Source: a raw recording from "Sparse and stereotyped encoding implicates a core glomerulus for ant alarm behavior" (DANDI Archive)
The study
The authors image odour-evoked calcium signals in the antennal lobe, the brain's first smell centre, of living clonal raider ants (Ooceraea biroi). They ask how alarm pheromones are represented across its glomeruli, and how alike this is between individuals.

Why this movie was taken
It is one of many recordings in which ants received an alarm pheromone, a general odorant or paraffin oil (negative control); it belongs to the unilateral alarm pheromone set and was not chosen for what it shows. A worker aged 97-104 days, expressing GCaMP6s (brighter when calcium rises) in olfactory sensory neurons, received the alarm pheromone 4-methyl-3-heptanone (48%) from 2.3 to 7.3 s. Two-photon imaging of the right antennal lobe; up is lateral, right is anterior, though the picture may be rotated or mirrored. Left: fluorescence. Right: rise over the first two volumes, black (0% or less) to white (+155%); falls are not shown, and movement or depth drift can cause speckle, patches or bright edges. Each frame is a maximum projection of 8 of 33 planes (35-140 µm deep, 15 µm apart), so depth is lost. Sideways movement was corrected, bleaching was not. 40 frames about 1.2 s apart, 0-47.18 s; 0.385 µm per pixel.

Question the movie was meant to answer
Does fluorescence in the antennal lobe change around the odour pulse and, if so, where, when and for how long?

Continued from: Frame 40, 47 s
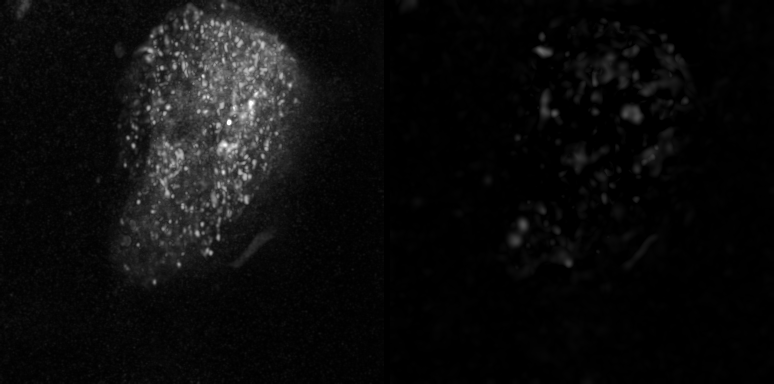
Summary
Sensory neurons in the antenna detect odour and send axons into the antennal lobe, where terminals sharing a receptor probably converge on one glomerulus. Receptor-driven firing lets calcium into those terminals, brightening GCaMP6s. Before the pulse (2.3-7.3 s) and until about 4 s, only faint, unstable patches appeared. From about 5 s, one compact group of axons in the anterior-middle lobe, about 10 µm across, gained signal while the tissue stayed near its resting position. Two small spots lateral to it followed by 6 and 8 s.

Around 15-16 s the brain shifted and largely stayed displaced to the end. The main site became a ring at the top of the scale in that step, so the jump is mostly a change of view. Its rim was nevertheless far brighter than at 2 s, when the tissue had briefly been in a similar position, so the calcium was real. The core then faded steadily, nearly gone by 38 s; the rim eased with motion-driven dips, broke up at 45 s and was almost gone at 47 s. The rounded patch lateral to the ring, the crescent and the medial patches followed tissue movement.

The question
Yes for one site. Fluorescence rose after the pheromone arrived in one anterior-middle glomerulus, from about 5 s until about 45 s, far beyond the 5 s pulse. In other recordings, the same ant responded at about the same place to a second 4-methyl-3-heptanone pulse, lasting some 40 s, and to 4-methyl-3-hexanol, fading by about 28 s. Two other ants given 4-methyl-3-heptanone also showed one dominant compact site from about 5 s, with a slow fall. With paraffin oil in another ant, patches flared and vanished; no site stayed above a 40% rise for more than five volumes, against 26 here. The two small lateral spots are possible weaker sites. Most of the lobe in the planes shown had no lasting rise that movement cannot explain. This agrees with published work: of about 500 glomeruli, medians of four in young and two in older ants responded to this pheromone [PMC11265976]. Motion, missing planes and hidden falls leave exact amplitude, duration and glomerulus number unsettled.

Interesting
1. The main axons' signal outlasts the nominal pulse by more than 35 s. The slow tail recurs in other recordings of this ant and in other ants, so drift alone cannot explain it. GCaMP6s is faster than this (time constant about 0.7 s in mouse sensory neurons [PMC5898788]). Lingering odour, slow unbinding, sustained firing or slow calcium clearance could all contribute. Fairly sure of the tail, not of its cause. Measuring odour at the antenna, lowering the dose and recording antennal spikes would separate these.

2. The responding site changes from a filled heart (15 s) to a ring (16 s onward) exactly when the brain shifts. A different slice through a glomerulus whose sensory terminals lie mainly in its outer region, as in honeybees [PMC4148592], would explain it. Moderately sure. Fine depth stacks with a synaptic counterstain would test it.

3. The rounded lateral patch seems to respond late and outlast the ring, but it overlies bright grains, rose already at 2 s before odour could act, and its fluorescence never exceeded that value. Displacement is the likelier cause. Fairly sure. A baseline taken at the matching depth, or three-dimensional motion correction, would settle it.

